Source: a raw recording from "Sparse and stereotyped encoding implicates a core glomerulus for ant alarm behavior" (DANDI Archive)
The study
The authors image odour-evoked calcium signals in the antennal lobe, the brain's first smell centre, of living clonal raider ants (Ooceraea biroi), using alarm pheromones, general odorants and a paraffin oil control. They ask how alarm pheromones are represented across glomeruli and how alike this is between individuals.

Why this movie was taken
It is one of many recordings in the unilateral alarm pheromone set, not chosen for what it shows. A worker aged 98-104 days expresses GCaMP6s in olfactory sensory neurons (ObirOrco-QF2, 15xQUAS-GCaMP6s); their axons end in glomeruli, which brighten as calcium rises. The alarm pheromone 4-methyl-3-hexanol (0.75%) is given from 2.3 to 7.3 s. Two-photon imaging of the right antennal lobe; up is lateral, right is anterior, though the picture may be rotated or mirrored. Left: fluorescence. Right: rise over the first two volumes, black 0% or less to white +150%; falls are not shown. Both are maximum projections of 8 of 33 planes (35-140 µm deep), so depths overlap. 40 volumes, about 1.2 s apart, 0-47.18 s; 0.385 µm per pixel. Sideways movement was corrected, depth drift and bleaching were not; movement can cause speckle, patches or bright edges at right.

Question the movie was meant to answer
Does fluorescence in the antennal lobe change around the odour, and if so where, when and for how long?

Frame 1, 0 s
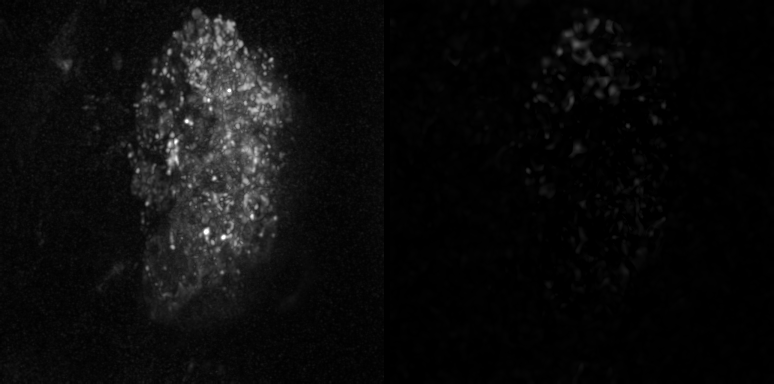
The antennal lobe of this ant is resting before the odour arrives, and its sensory axons already carry enough GCaMP6s signal to outline the lobe. Olfactory sensory neurons in the antenna each send an axon here. In ants and other insects, neurons sharing a receptor generally converge on one glomerulus, where they synapse onto projection neurons and local interneurons. Clonal raider ants have roughly 500 glomeruli, so the neuropil is finely divided. When an odorant opens the Orco-containing receptor channels, the neurons spike, calcium enters their terminals and GCaMP6s brightens, so the movie reports input to the lobe rather than its output. The test is which glomeruli 4-methyl-3-hexanol recruits, and for how long.

At rest the label is granular and uneven, strongest laterally and through the middle and weaker at the medial end. That pattern probably combines differences in axon density, indicator level and resting calcium, so brightness alone does not mark active glomeruli. The very bright puncta may be swollen terminals or indicator aggregates. The rise map holds only faint, scattered specks, somewhat denser laterally; because this volume is part of its own baseline, they most likely reflect slight movement or noise, and no glomerulus stands out as responding.

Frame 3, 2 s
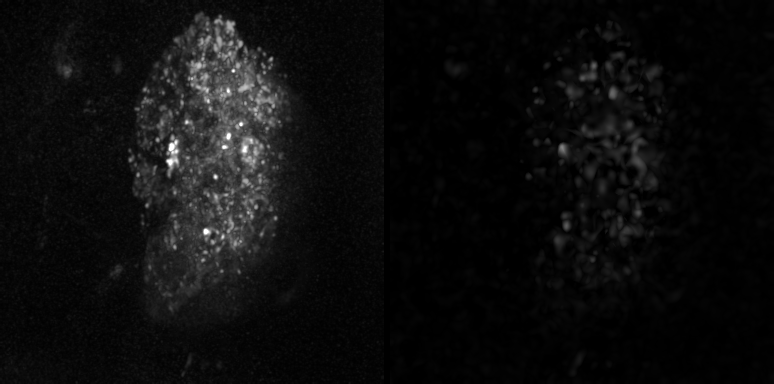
The lobe shows no clear odour response yet: its sensory terminals brighten only weakly and in scattered patches, with no glomerulus standing out strongly. The specks of the first volume had faded by 1 s, which supports reading them as movement or noise. Now small patches of rise spread through the middle of the lobe, and a bright cluster near the posterior edge and a rounded spot on the anterior side look stronger in the fluorescence itself.

The odour valve opens at about this moment, so the vapour has had little or no time to reach the antenna, open Orco-containing channels and load the terminals with calcium. Slight depth drift is the likelier cause: some bright puncta fade as others appear, and faint rises also occur in structures outside the lobe. This is also the first volume outside the baseline, so a noisier map is expected. Spontaneous firing or a very early response remains possible; a real one should persist and grow in the same glomeruli.

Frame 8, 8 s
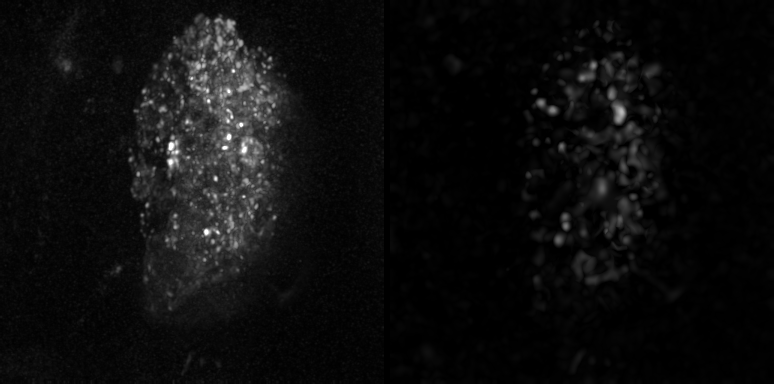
A small group of sensory terminals probably begins to respond as the odour pulse ends. Two spots about 5 µm apart, near the posterior edge of the lateral half, change little until 5 s, start rising at 6 and 7 s, and reach about +50% at 8 s. The same pair rises at 6-8 s in two other recordings of this ant, one with this odour and one with 4-methyl-3-heptanone, as expected if alarm pheromones drive axons of one or two glomeruli. The lag fits odour delivery: in another ant given 3% of this odour, glomeruli first brighten clearly at about 7 s, and the same laboratory averages volumes 1-5 as a pre-response baseline (PMC11265976).

A compact crescent in the lateral half also brightens abruptly at 8 s, by roughly 90%, and new puncta appear there in the fluorescence. The lobe as a whole does not jump at that moment, so calcium entry is plausible, but neither repeat shows a rise of this strength there and local movement remains possible.

The soft-edged patch in the middle of the lobe strengthens unevenly through 8 s but is a weaker candidate. It was already visible at 2 s, before the odour could act, and is there equally early in the 4-methyl-3-heptanone recording. Like most of the faint patches that keep their places, it probably reflects tissue resting slightly away from its baseline position.

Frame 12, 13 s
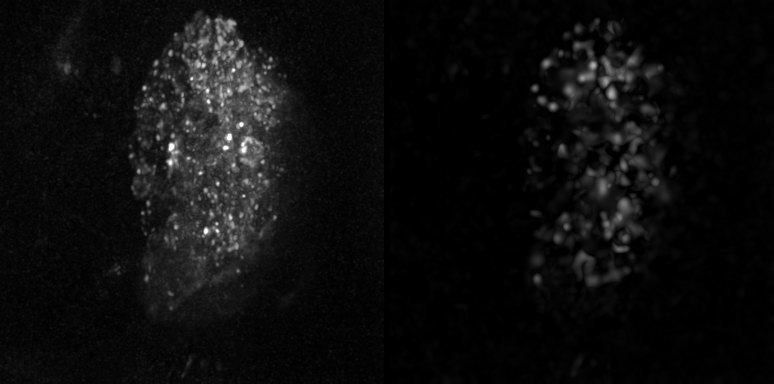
The posterior pair of terminals stays bright in the six seconds after the odour, at roughly +35%, as expected if odour or receptor activity outlasts the pulse and keeps calcium entering a few axons. In the same laboratory's work this is when responses are measured, in volumes 9-14 (PMC11265976), and alarm pheromones recruit only a few glomeruli, so a response this sparse is not surprising.

The crescent fades faster. It loses about half its peak rise by 12 s and keeps roughly a third at 13 s, in the fluorescence as well as in the map. A steep rise and a smooth fall over several seconds suit calcium being cleared from terminals with GCaMP6s lagging behind. A bright structure passing through the imaged depths would look similar, so it stays a candidate. Its different time course suggests that it and the pair are separate groups of axons, if both are responses.

Meanwhile small rises slowly accumulate across the lobe. The soft-edged middle patch persists, and a neighbour on its medial, anterior side grows stronger. Both accompany slow changes in the pattern of puncta without any overall brightening, so slow depth drift probably explains most of these new rises.

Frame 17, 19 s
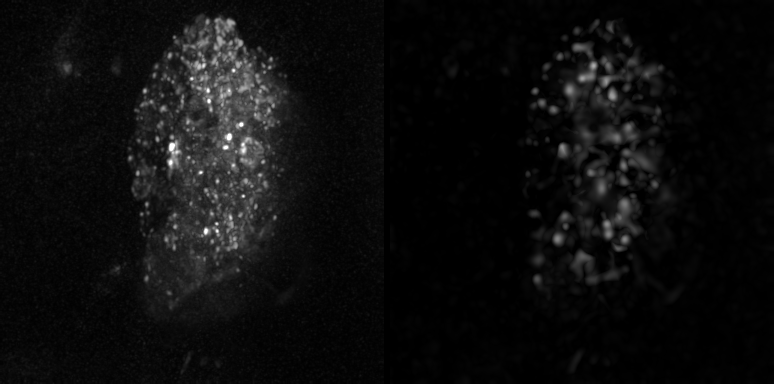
The posterior pair of sensory terminals remains raised almost twelve seconds after the odour ended, flickering between about +20% and +55%. GCaMP6s after a brief calcium pulse would normally fall faster, so continued input from residual odour or slow receptor deactivation would be needed. Such persistence occurs here: in another ant given 3% of this odour, the strongest glomerulus was still well above baseline at 19 s. The same pair also stays bright over this period in two other recordings of this ant.

The crescent has returned to its earlier level by about 17 s and does not come back. One rise and fall beginning when the odour should arrive is compatible with a short response in a few terminals, though its absence at that strength from the repeats leaves it uncertain.

Elsewhere the slow accumulation of rises seen up to 13 s has levelled off. The soft middle patch and its medial, anterior neighbour persist, but they were rising before the odour could have reached the lobe, so tissue resting at a slightly different depth explains them better. A lateral punctum strengthens around 16-18 s and then weakens, while the bright posterior cluster waxes and wanes between volumes; neither follows the odour.

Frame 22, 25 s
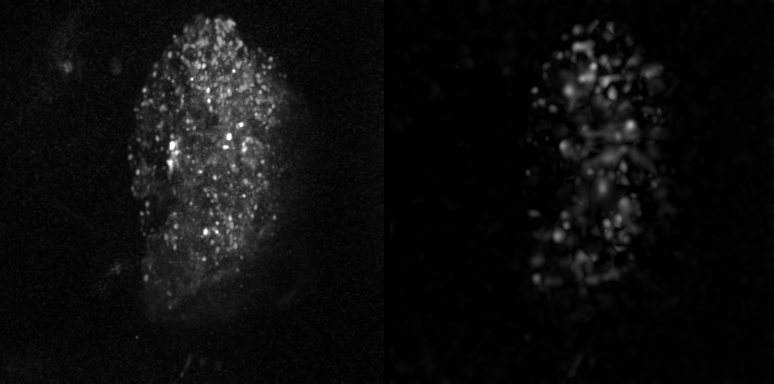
The posterior pair of sensory terminals begins to dim, which is how a long odour-driven calcium signal should end. It stays near +45% at 22-23 s and falls to about +30% by 24-25 s, some seventeen seconds after the odour ended. The other patches mostly keep their places and strengths, and the soft middle patch and its medial, anterior neighbour flicker without a steady decline, as expected for tissue offset from its baseline rather than active axons.

A set of faint, elongated rises running front to back across the middle of the lobe becomes clearer at 22-23 s, rearranges at 24 s and largely regains the 23 s pattern at 25 s. Glomerular activation should fill a compact, fixed territory and fade smoothly, so these shifting bands more likely come from tissue moving slightly. One small spot at the anterior end of a band looks stronger from 23 s; spontaneous firing could explain it, but so could the same movement.

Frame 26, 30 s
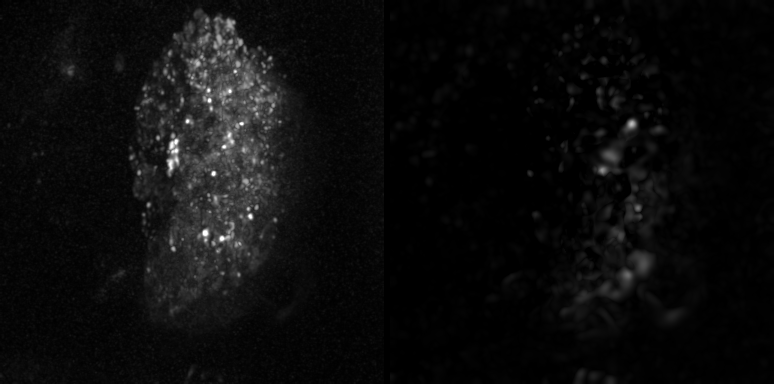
The posterior pair of sensory terminals returns to baseline, and then the brain shifts abruptly between 29 and 30 s. The pair is weak from 27 s and almost gone at 29 s, before the jump. It also falls at about 25-30 s in two other recordings of this ant, so the decline probably reflects calcium clearing, although a smaller movement at about 27 s may have hastened it here.

Until 29 s the other patches persist but weaken, and the front-to-back bands fade. Within one volume, most lateral rises then disappear and new ones appear at the medial end, including in structures outside the lobe. Bright puncta rearrange at the same moment, and the posterior cluster breaks into a segmented column. The label now resembles the first volume more than the pattern of the preceding twenty seconds, so part of the lobe has probably moved back toward its starting depth. GCaMP6s in separate glomeruli would be unlikely to switch so abruptly and together; a muscle contraction or gut movement is possible, but the movie does not show the cause.

The soft middle patch and its medial, anterior neighbour collapse in this jump, as expected if they marked an offset from baseline. The small anterior spot survives it and has been slightly stronger since 28 s, so spontaneous firing in a few axons is somewhat more plausible there. A structure extended in depth could also persist.

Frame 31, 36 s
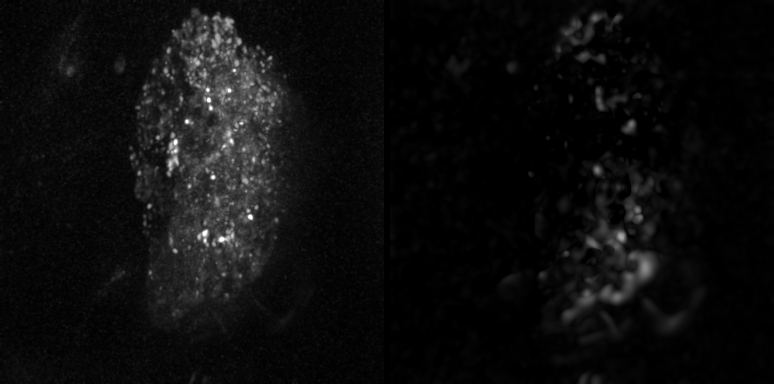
The lobe does not settle back after the jump. The tissue shifts a little further by 31 s, then holds its new position through 36 s, and the sensory axons give no identifiable odour response. The rises at the medial, anterior edge join into a curved band along the lobe margin and plateau, and patches return at the lateral tip from 31 s. Strands and spots outside the lobe brighten too, and one bright medial punctum in the fluorescence becomes a small cluster. Calcium entering a glomerulus should not alter all of these together, so the brain has probably come to rest at a different depth, bringing other axons and surface structures into the imaged planes.

A soft patch in the middle of the lobe is still present at 30 s but fades over the next two volumes, around the time the tissue finishes shifting. The small anterior spot persists, then weakens and loses its compact shape by 36 s. Fading spontaneous activity could explain that, but so could continuing slight drift.

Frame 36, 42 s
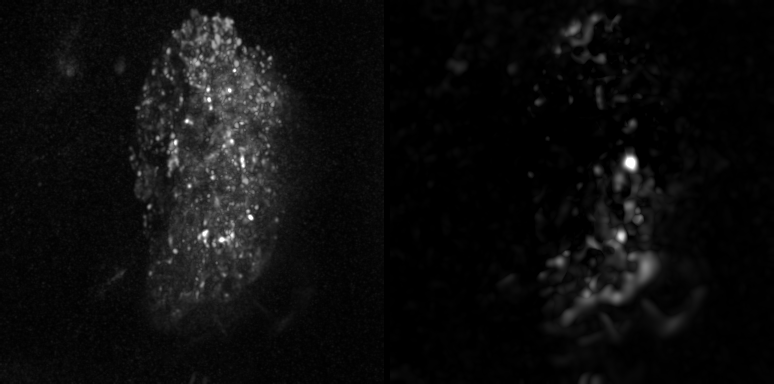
A small group of sensory axon terminals in the anterior half of the lobe brightens abruptly, the strongest local rise so far. It is absent at 40 s, appears within one volume at 41 s and holds at 42 s, just medial to the small anterior spot, which keeps dimming. In the fluorescence a short column of bright puncta appears there, while the curved medial margin, lateral tip and structures outside the lobe barely change.

Unlike the jump at 29-30 s, this change is confined to one compact place, as expected if a few axons of one glomerulus fired and loaded their terminals with calcium. It comes about 34 s after the odour ended, so spontaneous firing is more plausible than a response to 4-methyl-3-hexanol. Slight depth movement remains possible, because a mid-lobe punctum dims and the posterior cluster narrows over the same interval. A smooth decay over several seconds would favour calcium.

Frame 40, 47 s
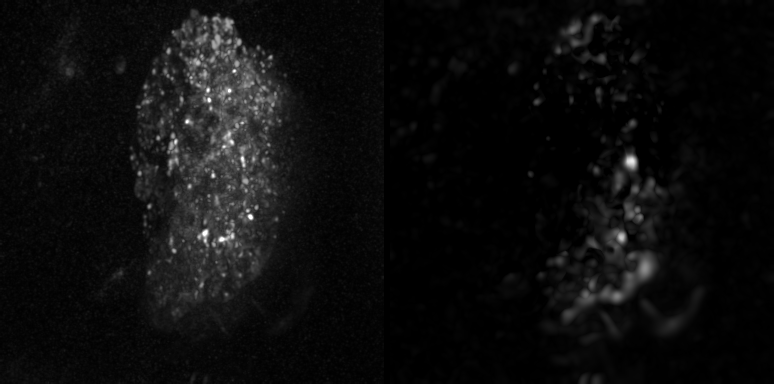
The anterior group of terminals dims gradually where it stands. It stays near its peak through 45 s, then loses about a quarter to a third of its rise by 46 and 47 s while its column of puncta remains visible in the fluorescence. An abrupt rise followed by a slower fall in one fixed spot fits a few axons of one glomerulus firing and then clearing calcium, so spontaneous activity gains some support. The fall is incomplete when the recording ends, and a bright spot elsewhere in the medial half also weakens slightly at 47 s, so slight depth drift could still account for it.

The curved medial margin and the structures outside the lobe hold steady, as expected if the brain is still resting in its displaced position. Across the recording, the best-supported answer to 4-methyl-3-hexanol is sparse: the posterior pair of spots rose from 6 to 8 s, stayed raised until about 23 s and was almost gone by 29 s, and similar timing in this ant's other recordings makes chance movement unlikely. The crescent at 8 s remains a possible second response. Others outside the eight projected planes could have been missed.

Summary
Olfactory sensory neurons carry odour information from the antenna to the glomeruli. When odorants open their Orco-containing receptors, spikes let calcium into the axon terminals and GCaMP6s brightens. Here the resting terminals already outlined the lobe. Weak, scattered patches rose from 2 s, before the odour could act; most reflect tissue resting away from its baseline position. A pair of spots near the posterior edge of the lateral half then rose from 6 to 8 s, stayed bright to about 23 s and was almost gone by 29 s. A lateral crescent brightened at 8 s and faded by about 17 s. The brain shifted abruptly at 29-30 s; many patches vanished and a medial, anterior margin appeared. The label then resembled the first volume more closely, so part of the lobe probably returned toward its starting depth, and the two-volume baseline may mix two positions. At 41 s a compact anterior group brightened, then partly dimmed by 47 s.

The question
The movie, read with other recordings, answers: probably yes, but sparsely. The posterior pair rises by about 50% at 6-8 s and outlasts the pulse by some fifteen seconds. The same pair rises at 6-8 s and fades at about 25-30 s in two other recordings of this ant, one with this odour and one with 4-methyl-3-heptanone, and no other place changes as consistently. The lag fits odour delivery, since another ant given 3% first responds clearly at about 7 s. The crescent at 8 s fits that timing, but is not reproduced at that strength. The persistent middle patches and most changes after 29 s follow tissue position, and the event at 41-47 s is too late to be a straightforward response. A widespread response in these planes is unlikely. No paraffin oil recording was compared, so an effect of airflow is not excluded; nor are decreases, or responses in the other 25 planes.

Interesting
1. The posterior pair may belong to a glomerulus shared by two alarm pheromones: both odours raise it, whereas only 4-methyl-3-heptanone also raised a spot at the anterior, medial margin in the recordings compared. Sparse alarm pheromone responses are known in this ant (PMC11265976). Confidence is moderate. Paraffin oil and general odorants, imaged through all planes, would test whether the pair is selective.

2. The lateral crescent at 8 s and the anterior terminals at 41-47 s both rise within one volume and fade more slowly in place. The first may be a variable odour response, the second spontaneous firing by a few axons. Confidence is low to moderate. Repeated odour pulses and long odour-free recordings with a second, calcium-insensitive label would separate calcium from movement.

3. The brain seems to move between two resting positions, early in the movie and partly back at 29-30 s, perhaps through muscle or gut contraction. I am fairly confident of movement, but not of its cause. Filming the antennae, mouthparts and body during imaging, with odour and control pulses, would show what drives it and whether alarm pheromone does.

